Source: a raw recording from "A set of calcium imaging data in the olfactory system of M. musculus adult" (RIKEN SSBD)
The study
Two-photon calcium imaging in living adult mice, from sensory neurons to mitral/tufted cells, comparing activity during nasal airflow and during odors at several dilutions.

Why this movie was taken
It is one trial of a concentration series that includes octylamine, 'Pna' and blank trials; nobody chose it for what it shows. Here the odor is 'Pna' (probably phenethylamine) at 1:8100, the most dilute of the Pna trials listed with it; name and dilution are inferred from the file label. The mouse is tracheotomized, with artificial sniffing, one cycle per 0.6 s (inferred). GCaMP3 (brighter when calcium rises) is in mitral/tufted cells, inferred to be dendrites in glomeruli. Both panels show the same 509 x 24 µm strip. Top: fluorescence, gray. Bottom: dF/F against the mean of 48-53 s, blurred by 4 µm: black no change, red +30%, yellow +80%, white +150% or more, blue -25%, cyan -50%. Frames are 0.106 s apart, each the mean of 3 scans, covering 48.0-69.8 s of a 73 s recording. Odor onset, about 55 s, is inferred from other trials and unconfirmed here; odor end is unknown. There is no motion or bleaching correction, and detector offset is not subtracted.

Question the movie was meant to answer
Does fluorescence in the strip change around the presumed odor time, and if so where, when and in which direction?

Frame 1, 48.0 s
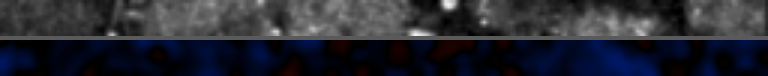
The strip crosses the glomerular layer of a living mouse olfactory bulb, where sensory neurons expressing the same odorant receptor converge on one glomerulus and excite the apical tufts of mitral and tufted cells. GCaMP3 in those tufts brightens as synaptic drive and spikes let calcium in. The textured patches of neuropil are probably parts of several glomeruli, and the darker gaps between them are probably borders or vessels. The few compact bright spots in and beside the gaps could be somata or thick dendrites cut in cross-section.

In other work, airflow alone can drive this pathway, since sensory neurons respond to mechanical stimulation as well as odor, and local inhibitory interneurons can hold mitral/tufted cells below their resting activity. Artificial sniffing fixes that rhythm here, so the trial asks whether a very dilute odor, probably phenethylamine, adds excitation or suppression to it, and in which glomeruli.

About 7 s before the presumed odor, the dendrites are near baseline. Calcium signal is slightly below the reference mean over much of the neuropil, with only faint, scattered positive spots and no strongly active glomerulus. The shallow dip could be a low phase of the sniff cycle, slow drift or noise; one frame cannot separate these.

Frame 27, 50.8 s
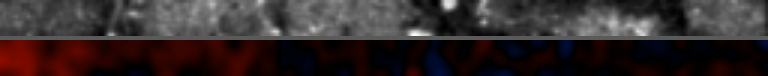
Mitral/tufted dendrites are already following the artificial sniff before the presumed odor. Calcium in the brightest patch peaks at about 48.2, 48.9, 49.5, 50.0 and 50.6 s, swinging from roughly -8% to +8% with the 0.6 s period of one sniff. The dim end neuropil and the patch beside it keep the same period but peak about 0.1 s later, while the middle neuropil barely moves. In other work, airflow alone activates sensory input to about half of glomeruli, to differing degrees (PMC13116878), so each patch probably receives its own strength and timing of airflow drive.

The delay explains why one patch can be high while another is low, without needing opposition between them. Sideways movement in step with the sniff is negligible, though small axial movement remains possible. The dim end neuropil adds something less regular: at 50.8 s it reaches about 11%, its largest peak yet, while the neighbouring patch shows an ordinary peak of 5%. A dilute-odor response must stand out from this rhythm.

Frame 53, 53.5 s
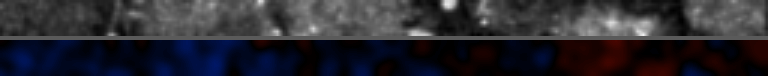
Mitral/tufted dendrites keep cycling with the artificial sniff around an unchanged mean, with no sustained activation or suppression. The brightest patch peaks at about 51.2, 51.8, 52.4 and 53.1 s, the last at roughly 11%, falls to about -4% and is rising again at 53.5 s. The patch beside the dim end neuropil and the dim end itself are still at their low point then, about 4-5% below baseline, as expected if they lag by 0.1 s.

The dim end neuropil's stronger activity lasts two cycles: it falls to near 1% at 51.1 s, peaks again at about 8% at 51.4 s and is back in its usual range by 52.1 s. That fits a brief increase in local drive riding on the sniff.

The cycling fills each patch instead of pairing gains and losses at opposite edges, which favours input shared by the tufts of one glomerulus over sideways movement. The peak at 53.1 s belongs to this rhythm and is not evidence of an odor response.

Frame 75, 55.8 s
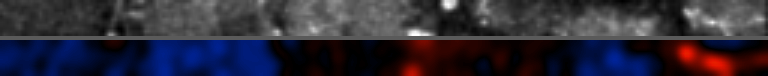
A small set of mitral/tufted processes has probably switched on in the patch just beyond the brightest one. Calcium there stays near baseline until 55.2 s, then a thin, curved band climbs to about 25% by 55.5 s, about 30% at its brightest, and stays near 20-25% at 55.8 s. The compact bright structure in the mid-strip gap starts almost with it, at 55.4 s, reaching about 20%. Neuropil beside the band stays flat or dips, so the active element is probably one dendrite or a few branches. The same structures light up near this time in two stronger trials of this odor, and not in a no-odor trial of the same field, which supports an odor response over movement.

The patch next to the dim end neuropil misses a sniff. It peaks at 54.4 and 55.0 s, but at the next due time, near 55.6 s, it stays about 6% low, then sinks to -11% at 55.8 s. Local inhibition or a lost volley of input could do this; a weaker failure in the no-odor trial means it need not be the odor. The brightest patch is at the usual low point of its cycle at 55.8 s, though its last peak was small.

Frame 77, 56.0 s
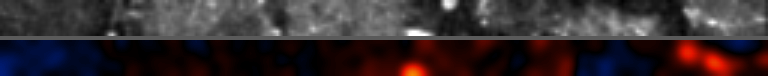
Mitral/tufted tufts in the patch next to the dim end neuropil come out of their dip almost at once. Calcium is still about 8% low across the patch at 55.9 s, then at baseline by 56.0 s. A return within about 0.1 s falls at the next due sniff, so it fits renewed synaptic drive after one missed cycle and weakens the case for sustained suppression there.

The active processes beyond the brightest patch hold at roughly 25-30%, near 40% at their brightest, now for about 0.6 s, or one sniff cycle, which favours continued input over a single brief transient. The compact bright structure in the mid-strip gap, possibly a soma or thick dendrite, climbs from about 25% to nearly 60% at its brightest, while neighbouring neuropil rises only weakly. It is probably a second activated element: it also lights up in stronger trials of this odor but not in a no-odor trial, although the strip's edge cuts it. The brightest patch stays weakly low.

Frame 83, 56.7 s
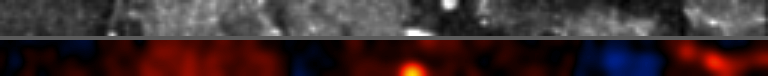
Mitral/tufted tufts in the patch next to the dim end neuropil resume their sniff rhythm and begin to exceed it. Calcium peaks at about 7% at 56.2 s, dips to -4% at 56.5 s, then jumps to roughly 12% across the patch by 56.7 s, larger than any peak before the presumed odor and stopping at the border. The 0.6 s interval continues the earlier rhythm, so each sniff is probably now delivering more drive. That extra drive need not be odor: in a no-odor trial of the same field this patch also begins enlarged transients at 56.1 s, perhaps from a change in airflow, solvent or trace odor.

The active branches beyond the brightest patch and the compact mid-gap structure both sag around 56.3-56.4 s and recover. The branches only regain about 25%, while the compact structure reaches nearly 80% at its brightest, so excitation there may be building.

The brightest patch averages about 8% low, now for about 0.9 s. Its peaks at 56.0 and 56.6 s no longer reach baseline, so this is more than the usual low phase; inhibition or lost input could explain it.

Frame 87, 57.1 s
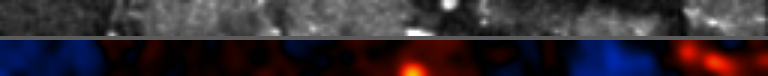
Mitral/tufted tufts in the patch next to the dim end neuropil complete another brief transient. Calcium peaks at roughly 16% at 56.8 s and falls to near baseline by 57.1 s, about 0.6 s after the last trough. It halves within about 0.2 s, which GCaMP3 can follow: its half-decay after short spike bursts is near 0.19 s in cortical slices (PMC3465963). A short volley of sniff-timed input is therefore enough to explain the speed.

The active branches beyond the brightest patch weaken to about 12% at 56.9 s and recover to around 27% at 57.1 s, again one cycle after their previous sag. Their input is probably sustained but modulated by airflow. The compact mid-gap structure sags at 57.0 s and is climbing again, to nearly 70% at its brightest.

The brightest patch stays about 8-12% low, now for about 1.3 s, which strengthens the case for inhibition or lost input. The dim end neuropil sinks to about -7%, within its ordinary range.

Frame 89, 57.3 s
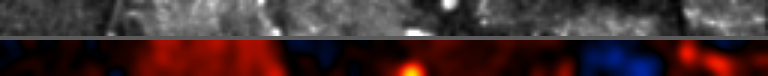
Mitral/tufted tufts in the patch next to the dim end neuropil begin a third transient since their dip, keeping to the artificial sniff. Calcium climbs from near baseline at 57.1 s through about 5% to roughly 17% at 57.3 s, about 0.6 s after the last rise. It fills the patch and stops at the border while the adjoining neuropil stays near baseline, as expected if one glomerulus's tufts share sensory input. Breathing movement at a similar rate is a weaker alternative, since sideways shifts are negligible and adjoining neuropil is flat, but axial movement is not excluded.

The dim end neuropil returns from its low phase to baseline in the same two steps, as part of the shared airflow timing. The compact mid-gap structure climbs back to about 80% at its brightest, matching its earlier high, so its drive looks modulated rather than fading. The branches beyond the brightest patch hold near 25%. The brightest patch stays about 7-9% low, now for roughly 1.5 s, still consistent with inhibition or lost input.

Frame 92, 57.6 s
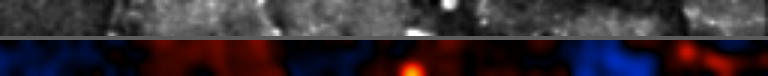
Mitral/tufted tufts in the patch next to the dim end neuropil finish the rise of their third transient and relax. Calcium peaks near 19% at 57.4 s, then more than halves by 57.6 s. Peaks at about 56.2, 56.8 and 57.4 s follow successive sniffs, each larger than the one before.

The active branches beyond the low patch, and the compact mid-gap structure, weaken around 57.5 s and partly recover at 57.6 s, while the tuft patch is falling. Their earlier sags, near 56.3 and 56.9-57.0 s, fit the same interval, so these elements follow one rhythm at different phases, with the branches ahead by roughly 0.2 s. In other work, tufted cells start firing earlier in the breathing cycle than mitral cells in freely breathing anesthetized rodents, a distinction less reliable with artificial inhalation (PMC7485133); glomerulus-specific input timing could also do this.

The previously brightest patch deepens again to about -13%, low for 1.8 s, so suppression persists across about three cycles. The dim end neuropil is in its low phase at 57.6 s.

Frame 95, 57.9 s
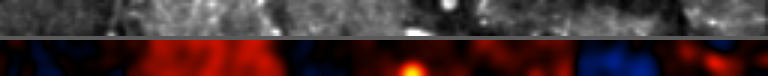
Mitral/tufted tufts in the patch next to the dim end neuropil begin a fourth transient, again on the 0.6 s interval. Calcium bottoms at about 5% at 57.7 s and climbs to roughly 19% by 57.9 s, filling the patch up to its border. Earlier troughs were about -11%, -4% and +1%, so the floor has been climbing cycle by cycle, probably because each volley arrives before calcium and GCaMP3 have fully relaxed, or because the drive is growing. Pure breathing movement explains the rising floor less easily, though slow axial drift could add it.

The active branches strengthen while these tufts are at their trough and weaken slightly as the tufts rise, supporting different phases. The compact mid-gap structure reaches about 85% at its brightest. The low patch eases to about -7% but remains suppressed after 2.1 s, while neuropil just across its border rises by about 7%, so the suppression is local.

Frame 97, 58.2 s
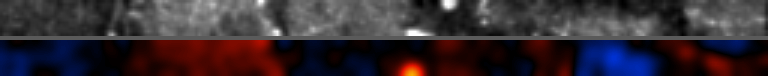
Mitral/tufted tufts in the rhythmic patch relax from their fourth transient. Calcium falls from about 19% at 57.9 s to roughly 10% at 58.2 s, keeping to the 0.6 s interval. The peak is no higher than the third, so growing drive now looks less likely; the elevated floor must still be tested at the coming trough.

The active branches fall to about 12%, and the compact mid-gap structure to about 65% at its brightest. Their sags recur near 56.3, 56.9, 57.5 and 58.1 s, about 0.2 s ahead of the tuft troughs. The brightest patch led these tufts by about 0.1 s before the presumed odor, so a fixed order of sniff timing among neighbours was already in place.

The suppressed patch deepens again to about -12%, low for 2.4 s. A fall shared by so many elements probably reflects the low-drive part of the sniff cycle; axial movement explains it less well because the middle neuropil stays flat.

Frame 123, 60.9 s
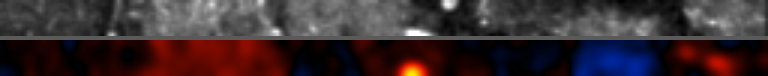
Mitral/tufted tufts in the rhythmic patch keep answering every sniff, with little further build-up. Five transients follow one another at about 58.6, 59.1, 59.8, 60.4 and 60.9 s, reaching 20% at first, no higher than before, and about 14% by the end. Calcium sinks to 3-6% between them. The floor therefore stops climbing and settles just above baseline, as expected when each volley's calcium is mostly cleared before the next. In a no-odor trial of the same field this patch also cycles at these times, with slowly shrinking peaks, so airflow, solvent or trace odor could sustain it.

The active branches and compact mid-gap structure stay on throughout, rising and falling with each sniff about 0.1-0.2 s ahead of the tufts. The branches' peaks ease only slightly, from about 22% to 20%.

The brightest patch remains about 10% low on average, now for some 5 s. Its sniff cycle persists at about half its earlier size, so inhibition or lost input has cut both its resting calcium and its response to each sniff. Axial drift would not readily shrink the cycle like this.

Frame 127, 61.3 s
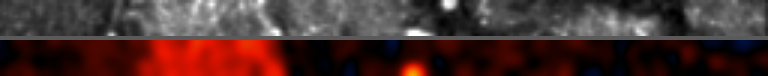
Mitral/tufted tufts in the suppressed patch return to baseline for the first time in more than 5 s. Calcium stays about 13% low through 61.1 s, eases to -5% at 61.2 s and is about 2% high at 61.3 s. Inhibition may have lifted, or input returned, but one frame cannot show that the recovery lasts.

The rhythmic patch sags to about 5%, then jumps to 27% at 61.3 s, stopping at its border. The jump comes when the next sniff is due, but in one step it passes every earlier peak, so something beyond the regular volley has been added. The middle neuropil stays flat, which argues against shared movement.

The active branches do not join this rise: they fade from about 17% to 5%, the weakest since their onset, while the compact mid-gap structure dips and partly recovers. Branches losing their drive just as suppression lifts and the rhythmic tufts surge fits an odor leaving the nose, about 6 s after the branches first rose, but odor end is unknown.

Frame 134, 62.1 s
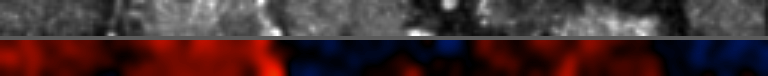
Mitral/tufted tufts in the rhythmic patch fire their largest transient yet, then relax. Calcium climbs from 27% to about 51% by 61.5 s, filling the patch to its sharp border, then decays to roughly 16% by 62.1 s with no clear new rise. The same tufts produce a closing peak of 53-54% in two stronger trials of this odor but none in a no-odor trial, so the peak probably marks release from inhibition as the odor leaves. In other work, odor-offset responses occur in a few percent of glomerular regions and juxtaglomerular cells (PMC3578271).

The suppressed patch falls back to about -9% by 61.8 s, then climbs to 7-9% at 62.0-62.1 s, its first clear excess since suppression began and one sniff after its return at 61.3 s. The compact mid-gap structure makes a last peak at 61.4 s and then fades to about 12%, and the active branches' patch slips below baseline.

Excitation and suppression waning together strengthen the case that the odor effect is ending. The dim end neuropil rises to about 14% at 61.5 s and 13% at 62.1 s, so part of the drive is shared.

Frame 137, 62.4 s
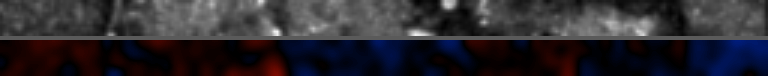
Mitral/tufted tufts in the rhythmic patch lose nearly all their extra calcium. Signal there holds near 16% through 62.2 s, then drops to roughly 8% at 62.3 s and near baseline at 62.4 s. The brief hold falls where the 0.6 s interval predicts the next peak, so a weak volley may have slowed the decay, but no full transient follows the large one. A bright process at the patch's border stays about 7% high on average and twice that at its brightest, so calcium clears unevenly.

The dim end neuropil fades alongside, from about 13% to 3%, as would happen if both share a falling drive. The formerly suppressed tufts fall from about 7% to just below baseline, the ordinary low phase of their sniff cycle.

The compact mid-gap structure reaches baseline, while the active branches' patch sinks to about -5 to -8%. That fits a waning odor response followed by local inhibition or reduced input, although axial drift could also lower that patch.

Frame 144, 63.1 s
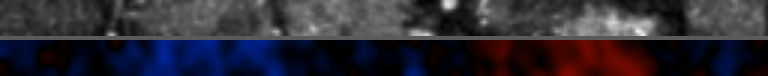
Mitral/tufted tufts in the formerly suppressed patch follow the sniff again and briefly overshoot it. Their calcium peaks at about 13% at 62.6 s, dips to -4% at 62.9 s and is back near 10% at 63.1 s. With the peak at 62.0 s, these rises lie 0.6 s apart and mostly exceed the usual pre-odor peaks of 4-8%, which fits sniff-timed drive getting through once inhibition lifts, with a modest rebound. The rebound is larger in the stronger trials of this odor. Neuropil toward the mid-strip gap rises weakly too, so some drive may be shared.

The tufts that cycled earlier show no clear transient. Signal there hovers near baseline until 62.8 s, then falls across the patch to about -9% by 63.1 s. This need not mean that odor drove their earlier rhythm: in a no-odor trial they also lose their enlarged transients soon after 62.3 s and fall below baseline. Whatever enlarged their response, perhaps airflow, solvent or trace odor, has probably ended.

The active branches' patch stays slightly low and the compact mid-gap structure falls to about -9%, consistent with a finished odor response.

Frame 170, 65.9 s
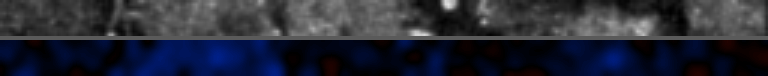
Mitral/tufted tufts in the formerly rhythmic patch have settled into a lower-calcium state with a weaker rhythm. Signal there averages about 7% below baseline, briefly nears zero at 63.9 s and sinks to about -10% at 65.5 s. A 0.6 s ripple of 2-3% persists, about half its pre-odor size, so airflow still reaches these tufts but moves them less. The middle neuropil across its border stays near baseline, which argues against uniform bleaching. A similar low state follows the enlarged transients in a no-odor trial, so it is not specific to this odor; adaptation, local inhibition or loss of a background drive could explain it, as could slow axial drift.

The formerly suppressed tufts cycle with every sniff. Their peaks settle from about 11% at 63.2 s to 6-7% from 63.8 s onward, near their pre-odor size, so the rebound lasted only about two or three cycles. At 65.9 s they are in a low phase. The active branches' patch ripples weakly in step, and nothing approaches the earlier odor-period transients.

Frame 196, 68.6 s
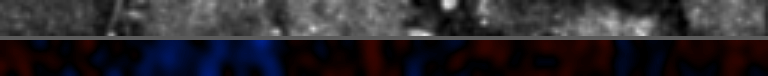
Mitral/tufted tufts in the formerly rhythmic patch remain in their low-calcium state, now for about 5.6 s. Calcium averages about 9% below baseline, deepest at roughly -12% around 66.6 and 67.2-67.3 s, and eases to about -5% by 68.6 s. A faint 0.6 s ripple still crosses it. The middle neuropil beyond that border stays near baseline, so the deficit is local. Adaptation or persistent inhibition could explain it, though the similar deficit in a no-odor trial means odor is not required and slow axial drift remains possible.

The formerly suppressed tufts answer every sniff, with peaks of about 3-6% and low points near -7%, close to their pre-odor rhythm. The active branches' patch ripples in step more weakly. No odor-period pattern returns: the branches and compact mid-gap structure do not reactivate, consistent with the odor effect having ended.

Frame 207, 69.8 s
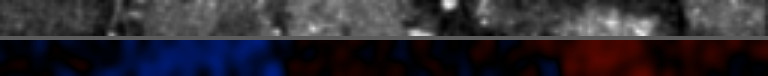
Mitral/tufted tufts in the formerly suppressed patch keep following airflow. Calcium there is about 8% low at 69.0 s, slightly high at 69.2 s, low at 69.5-69.6 s and back to about 8% at 69.8 s, one sniff after the last rise. The active branches' patch follows weakly, so drive or axial movement may be shared.

The formerly rhythmic tufts stay about 7-12% low up to their border, now for nearly 7 s, with only a small sniff ripple. Airflow input still reaches them but moves their calcium about half as much as before the presumed odor, which fits adaptation or inhibition; slow axial drift remains possible.

Across this trial, the likely odor effect was local: sustained, sniff-modulated activation of a few processes and one compact structure, suppression of another patch with a brief rebound, and a large closing transient in the rhythmic patch. That patch's ordinary enlarged transients also occur without odor, so they are not good evidence for it. Odor time remains unconfirmed.

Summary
In each glomerulus, sensory neurons sharing one receptor excite mitral/tufted tufts, while local interneurons can inhibit them; GCaMP3 reports the resulting calcium. From 48.0 s the patches cycle at 0.6 s, the sniff period, the brightest patch about 0.1 s ahead of the patch beside the dim end neuropil. At 55.3-55.4 s, a few processes beyond the brightest patch and a compact mid-gap structure, possibly a soma or thick dendrite, switch on. The processes hold near 20% and the compact structure reaches 60-85%, both modulated by the sniff, until about 61 s. The brightest patch runs about 10% low from 55.8 to 61.2 s, with its sniff cycle halved. From 56.7 s the patch beside the dim end answers each sniff with enlarged transients, mostly 14-20%, then one closing peak of about 51% at 61.5 s. By 62.4 s most of this has collapsed. The suppressed tufts overshoot modestly for two or three sniffs and then resume their earlier rhythm. The other patch falls about 9% low by 63.1 s and stays mostly 5-12% low to the end, with a weak ripple.

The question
Yes, locally, though one trial cannot prove the cause. Two elements rise at 55.3-55.4 s, the brightest patch is lowered from 55.8 s, and both changes end around 61-62 s. The same processes, compact structure and suppressed patch change in the same direction in two stronger trials of this odor, and not in a no-odor trial of the same field. The closing peak is likewise shared with those odor trials and absent without odor. These are the changes best attributed to odor. The enlarged transients in the patch beside the dim end are different: the no-odor trial shows them too, from 56.1 s to about 62.3 s, and followed by a low state, so airflow, solvent or trace odor could produce them. Sideways movement is far too small to explain the pattern; axial movement, odor timing and the sniff record remain unchecked.

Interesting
First, the rhythmic patch gives its largest transient (about 51%) just as the suppressed patch recovers and the active processes fade. In the no-odor trial its first transients are the largest, up to 39%. Odor may recruit inhibition that holds back a drive common to both kinds of trial, released when the odor leaves. Confidence is high for the event, moderate for a link to odor ending, low for the mechanism. Varying odor duration, with airflow held constant, would test it.

Second, suppression lowers both the resting calcium and the sniff cycle of the brightest patch, and in the strongest trial of this odor its cycle almost disappears. Lost sensory drive is a serious candidate, since in other work suppressed mitral/tufted calcium was nearly always accompanied by reduced glutamate input (PMC8059884). Confidence is high for the change, low for the cause. Imaging glutamate or sensory terminals together with tufts would separate input loss from inhibition.

Third, the compact structure and processes respond about as strongly here, at the greatest dilution, as in the 1:100 trial. They may belong to a very sensitive pathway that is already near saturation. Confidence is low to moderate, with one trial compared at each dilution. Further dilutions and repeats would tell.

